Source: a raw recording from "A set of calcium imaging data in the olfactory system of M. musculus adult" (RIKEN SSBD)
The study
In vivo two-photon GCaMP imaging of the adult mouse olfactory system, at sensory neuron cell bodies, their axon terminals in glomeruli, and mitral/tufted cells. It compares activity during nasal airflow and during odors at several dilutions.

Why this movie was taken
It is the airflow trial in a group of olfactory sensory neuron (OSN) recordings; the others use valeraldehyde, benzaldehyde or amyl acetate at 1:1000. An anesthetized mouse expresses GCaMP3 (brighter when calcium rises); OSN cell bodies in the olfactory epithelium are filmed. The file label suggests airflow of 200 mL/min in 250 ms pulses. Stimulus times were not recorded; onset at about 11 s is only inferred from signal timing in sampled trials of the series. Both panels show the same 378 x 119 µm field, about 1 µm per displayed pixel. Top: fluorescence in gray, lightly smoothed. Bottom: dF/F against the mean of 4-9 s, 3 µm blur: black no change, red +18%, yellow +48%, white +90% or more, blue -15%, cyan -30%. There are 333 frames, 0.105 s apart, covering 0.0-34.9 s. Motion and bleaching are not corrected, so drift and noise can also appear as color.

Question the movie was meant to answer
Does OSN calcium change during artificial nasal airflow and, if so, in which cells and when?

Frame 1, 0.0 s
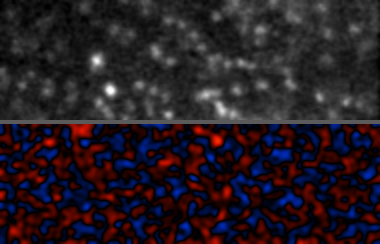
The olfactory sensory neurons are at their pre-stimulus baseline, with no cell standing out as clearly active. Each neuron is bipolar: a dendrite carries cilia into the nasal mucus, and an axon runs to a glomerulus in the olfactory bulb. Work elsewhere shows that each mature neuron typically expresses one odorant receptor, so neighbours can differ in tuning. Receptor activation raises cAMP through Golf and adenylyl cyclase III, opening cyclic-nucleotide-gated channels; calcium entry then opens chloride channels, deepening the depolarization. The resulting spikes bring calcium into the soma through voltage-gated channels, and this is probably much of what somatic GCaMP3 reports.

Airflow without added odor asks whether these cells also sense mechanical force. Some isolated mouse neurons respond to pressure through the same cAMP pathway, though trace odorants carried in the air could also excite them.

Scattered somata, roughly 10 µm across, glow at rest against a dim epithelium. Two are especially bright, which could mean more GCaMP3, higher resting calcium or better focus; one image cannot separate these. The dF/F map is a fine mosaic of small rises and falls that do not consistently follow the somata, as expected from noise rather than coordinated calcium signaling.

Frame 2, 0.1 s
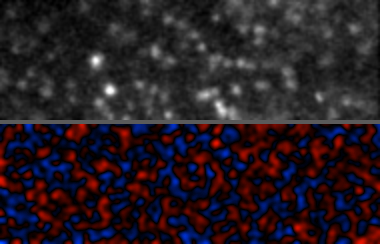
The neurons remain at rest, with no calcium change shared across the population. The same somata keep nearly the same brightness, while most of the dF/F mosaic rearranges within 0.1 s. GCaMP3 typically takes several hundred milliseconds to dim after calcium falls, so a real somatic transient should carry over into the next frame. Patches that flip sign this quickly are therefore mostly noise, which supports the earlier reading.

One small soma near the upper edge, right of center, is a possible exception: it sits modestly above its later baseline in both frames and is dimmer in the second. It could be the tail of a spontaneous discharge, since olfactory neurons fire at rest, partly through receptor-dependent basal cAMP signaling. A slight focus shift or chance could look the same, and two frames cannot decide. Being well before the inferred onset, it is not evidence of an airflow response.

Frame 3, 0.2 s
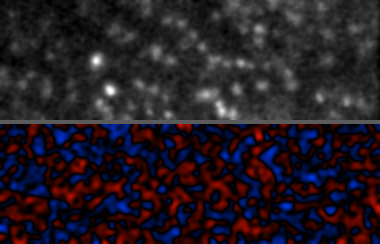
The olfactory sensory neurons remain at rest: no soma shows a calcium rise that builds on the previous frame, and the population does not shift together. The two brightest cells and most of the dimmer somata hold their places and nearly their brightness, while the dF/F patches rearrange again, often between cells rather than on them. A few faint somata look slightly stronger or weaker, but by no more than the flicker already seen.

The small soma near the upper edge, right of center, has dimmed again and no longer stands out in dF/F. That fits either the end of a small spontaneous discharge or a chance fluctuation. Its quick loss, against GCaMP3's usually slower decay, makes noise or a slight focus change somewhat more likely, without ruling out a fading tail. Low-rate spontaneous spiking could also continue unseen, because single spikes probably add too little somatic calcium to rise above this noise.

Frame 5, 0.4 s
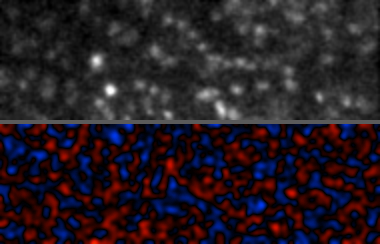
The olfactory sensory neurons stay at rest, with no soma building a calcium rise over these 0.2 s and no shift shared across the epithelium. The two brightest cells and the dimmer somata keep their places and nearly their brightness.

Right of center, one soma in the lower half dims slightly while a small neighbor farther right and a little higher brightens. Differently tuned neurons could drift apart like this through independent spontaneous firing, but both changes are about as small as the flicker elsewhere and neither has persisted, so noise is the simpler reading.

The stable positions also make a large tissue movement unlikely here, though small focus changes remain possible. This quiet stretch mainly shows how much a resting soma can appear to fluctuate: a convincing airflow response should exceed that, stay on the same cell for several frames, and follow the inferred onset.

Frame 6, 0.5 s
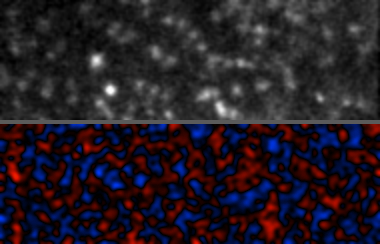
The olfactory sensory neurons are still at rest, with no calcium rise carried from the previous frame and no shift shared across the epithelium. The pair of somata right of center that had drifted apart do not continue: the one that dimmed is back near its usual level, and its small neighbor has lost its brightening. A somatic calcium rise strong enough to detect should fade over several frames with GCaMP3, so this quick reversal supports the noise reading.

Near the left edge, one faint soma now stands slightly above its baseline, while a few dim somata on the right weaken. Independent spontaneous firing could produce such a mix, but each change is new in this frame and within the existing flicker, so none counts as an event. The two brightest cells hold steady. They give no sign of a calcium change, although high resting fluorescence could make a small rise harder to see.

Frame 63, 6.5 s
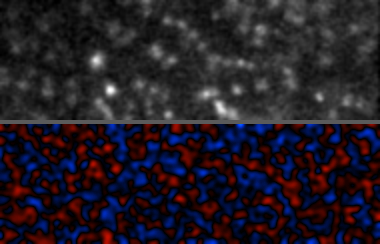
The olfactory sensory neurons have stayed near rest across these six seconds, still before the inferred airflow onset. The same somata occupy the same places, and the two brightest keep nearly the same fluorescence, so GCaMP3 shows no large, lasting calcium change or obvious tissue displacement between the two times. The faint soma near the left edge that stood out at 0.5 s is back among its dim neighbours, so that rise was not sustained.

A few dim somata, including one near the upper right, look weaker than at 0.5 s. Lower spontaneous firing could do this, but so could a slight focus drift or bleaching, and the change is small.

This moment falls inside the 4-9 s reference period, so dF/F averages near zero here by construction. It cannot reveal steady firing, only departures from it, and the patches over the last half second do not persist on particular cells.

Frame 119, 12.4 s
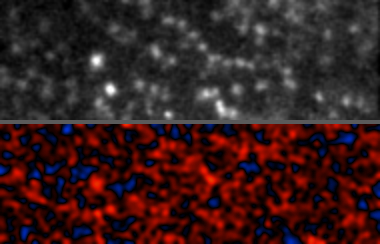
The olfactory sensory neurons have left rest: fluorescence jumps across the whole field at about 10.7 s, then settles by 12.4 s into a weak rise weighted toward cells. The jump itself is too fast for calcium. dF/F climbs about 6%, alike on somata and between them, part-way through a single scan, holds for 0.25-0.3 s and drops almost as abruptly; GCaMP3 took about 60 ms to rise and 220 ms to decay in beating heart cells (PMC4630588). Smaller steps follow every 0.5 s, which fits the labelled 250 ms air pulses. Each pulse probably pushes the epithelium slightly: the first shifts the image by about 0.4 µm, and a few somata dim while most brighten.

A second signal builds underneath. Between pulses, somata climb from about +3% at 11.1 s to +6% at 12.5 s, while the spaces between them reach only about +3%. The upper of the two brightest somata averages about +17% and the central row about +6%. This is what growing spiking would give, with calcium entering through voltage-gated channels, whether driven by mechanical force or by trace odorants. Its start is locked to the pulses, but a small focus change could still contribute.

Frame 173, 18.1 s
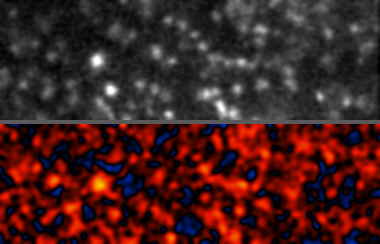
The olfactory sensory neurons have moved further from rest, and the rise now centres clearly on cell bodies. Averaged over each soma, the upper of the two brightest reaches about +36%, a soma at the lower edge +30%, one in the central row +22% and the lower bright soma +18%, while the spaces between cells average about +5%. Such unequal gains would fit neurons differing in receptor type or sensitivity.

Small steps of about 1% still repeat every 0.5 s, so the air pulses are continuing. Their abrupt edges suggest tissue movement rather than a calcium response to each pulse. The slow climb behaves differently: it builds smoothly between pulses and favours somata, whereas the first step lifted somata and background alike. A depth drift should dim some cells as it brightens others, yet almost all sampled somata have gained and none has clearly dimmed, which weakens that explanation. The tissue has also slid about 0.5 µm along the field, too little to create these whole-soma gains.

Repeated pulses are therefore probably summing into sustained spiking and calcium entry over about 7 s. The climb cannot distinguish mechanical force from trace odorants.

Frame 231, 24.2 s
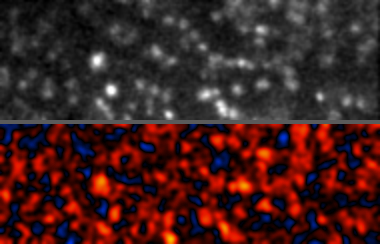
The olfactory sensory neurons reach their maximum near 20 s and are already declining by 24.2 s. The 0.5 s steps disappear after about 20.4 s, so the air pulses, roughly twenty of them, have almost certainly stopped, and the population turns downward at about the same time. The lift between cells falls from about +5.6% at its peak to +3.6%, and the average soma gain from +16% to +13%.

The cells do not turn together. The upper bright soma peaks at about +39% near 19.3 s and is down to +26%, whereas the soma in the central row peaks at about +39% only near 21.5 s, after the last pulse, and still averages about +33%. The lower-edge soma holds about +31%. If this is calcium, voltage-gated entry has fallen below extrusion in some neurons while others keep firing a little longer, perhaps because they differ in sensitivity, adaptation or how long their transduction outlasts the stimulus.

A caution remains: the two bright somata gain mostly on one side, as a tissue shift of about 0.6 µm would produce. That distorts the outline of the gain, but it is too small to account for the average rise over a whole soma or for the broad lift.

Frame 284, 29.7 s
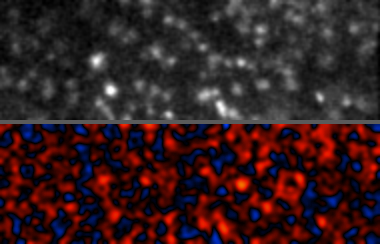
The olfactory sensory neurons are moving partway back toward rest, unevenly across cells. The lift between somata has shrunk from about +3.6% to +2.2%, and the average soma gain from about +13% to +8%. The upper bright soma has halved, to about +13%, while the soma in the central row still averages about +25% and the lower-edge soma about +23%.

The fall is smooth, with no 0.5 s steps, as expected now that the air pulses have stopped; adaptation during the stimulus is not needed to explain it. It is also far slower than GCaMP3's own decay, so the neurons themselves are probably recovering slowly. In these cells the exchanger NCKX4 removes the calcium that entered during a response and so ends it (PMC8092659), but slow extrusion from the soma, continued low-rate spiking or lingering trace odorants would all give a tail like this. Bleaching or returning focus could also lower the field a little.

The two bright somata still gain mainly on one side, so the small tissue shift persists. The central soma's gain sits on the cell itself, making it a stronger candidate for lasting calcium.

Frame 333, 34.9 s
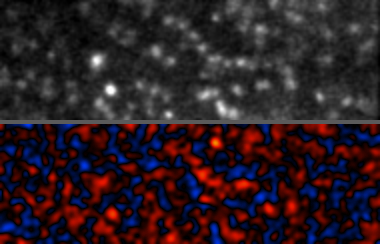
The olfactory sensory neurons have come most of the way back to rest. The lift between somata is nearly gone, at about +1%, and gains and losses there are close to balanced. The upper bright soma keeps only about +8%, whereas the central-row and lower-edge somata still average about +17%. The frame-to-frame swings in the central soma are too fast for GCaMP3 and are mostly noise around a raised mean, so its lasting elevation remains credible. If the shared rise was calcium, extrusion has largely caught up with entry in most cells and lags in a few; bleaching could add to the fall.

A small soma near the upper edge, probably the one noted at 0.0 s, brightens over the last three frames to about +27%. It has not been at rest: through this interval it has stayed near +12%, so the climb sits on a residual gain. Single-frame excursions almost as large occurred in it earlier, so this is more likely noise than a spontaneous burst, and the recording ends before any decay can test it.

Overall, the movie supports a weak, slow, uneven rise during the air pulses and a slow recovery after them, without showing whether force or trace odorants drove it.

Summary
Olfactory sensory neurons turn receptor activation into cAMP, channel opening and spikes; somatic GCaMP3 probably reports mostly the calcium those spikes admit. The neurons stay at rest until about 10.7 s. The whole field then jumps by about 6% within a fraction of one frame, holds for 0.25-0.3 s and drops back, and smaller steps repeat every 0.5 s until about 20.4 s. These roughly twenty steps almost certainly mark the air pulses, and their speed points to tissue movement rather than calcium. Beneath them a slow rise builds on the somata, averaging +6% at 12.4 s and +16% near 20 s, against about +6% between cells. The upper bright soma peaks near +39% at 19.3 s and the central-row soma near +39% at 21.5 s. After the pulses stop, fluorescence declines smoothly, and by 34.9 s most cells are near rest, with the central-row and lower-edge somata still about +17%. If this is calcium, entry outpaced extrusion while the pulses lasted and slowly lost ground afterward.

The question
Largely answered for when and where, not for how. Fluorescence rises during the pulses, peaks as they end and recovers over more than 10 s. The gain is widespread: 54 of 65 sampled somata exceed +10% near 20 s, with the upper bright, central-row and lower-edge somata among the strongest. Calcium is the most plausible cause of the slow part, because it centres on somata, no sampled soma clearly dims at its peak as a focus drift would predict, and correcting the tissue shift of about 0.6 µm leaves it unchanged. A contribution from slow depth change is not excluded. The pulse steps tie the rise to the airflow in time, but this is one trial without a no-flow or odor-scrubbed control, so mechanical force cannot be told from trace odorants.

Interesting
1. Airflow recruits many neurons weakly, whereas odors in the same field recruit few strongly. At 18-20.5 s about 82% of somata exceed +10% here, against 30% with valeraldehyde, 20% with benzaldehyde and 11% with amyl acetate, yet the best odor responders reach +80% or more and none here exceeds about +40%. Part of the breadth is the higher background lift in this trial. A weak mechanical drive shared by many receptor types would fit (moderate confidence); so would a mixture of trace odorants. Filtered air, then cAMP-pathway block or CNGA2 loss, would test the mechanism.

2. The upper bright soma gains more with airflow (about +38%) than with any of the three odors (about +6 to +17%), while the central-row and lower-edge somata respond far more strongly to valeraldehyde (about +82% and +67%). The upper cell may be unusually force-sensitive or tuned to something in the air (low confidence). Graded flow rates in repeated trials, then receptor sequencing of these cells, would test this.

3. The pulses leave abrupt steps at all sampled depths of brightness, but no clear calcium transient per pulse. The somata may integrate 2 Hz input, or movement may hide small transients (moderate confidence). Motion-corrected imaging with a calcium-insensitive red marker, and faster frames, would separate them.

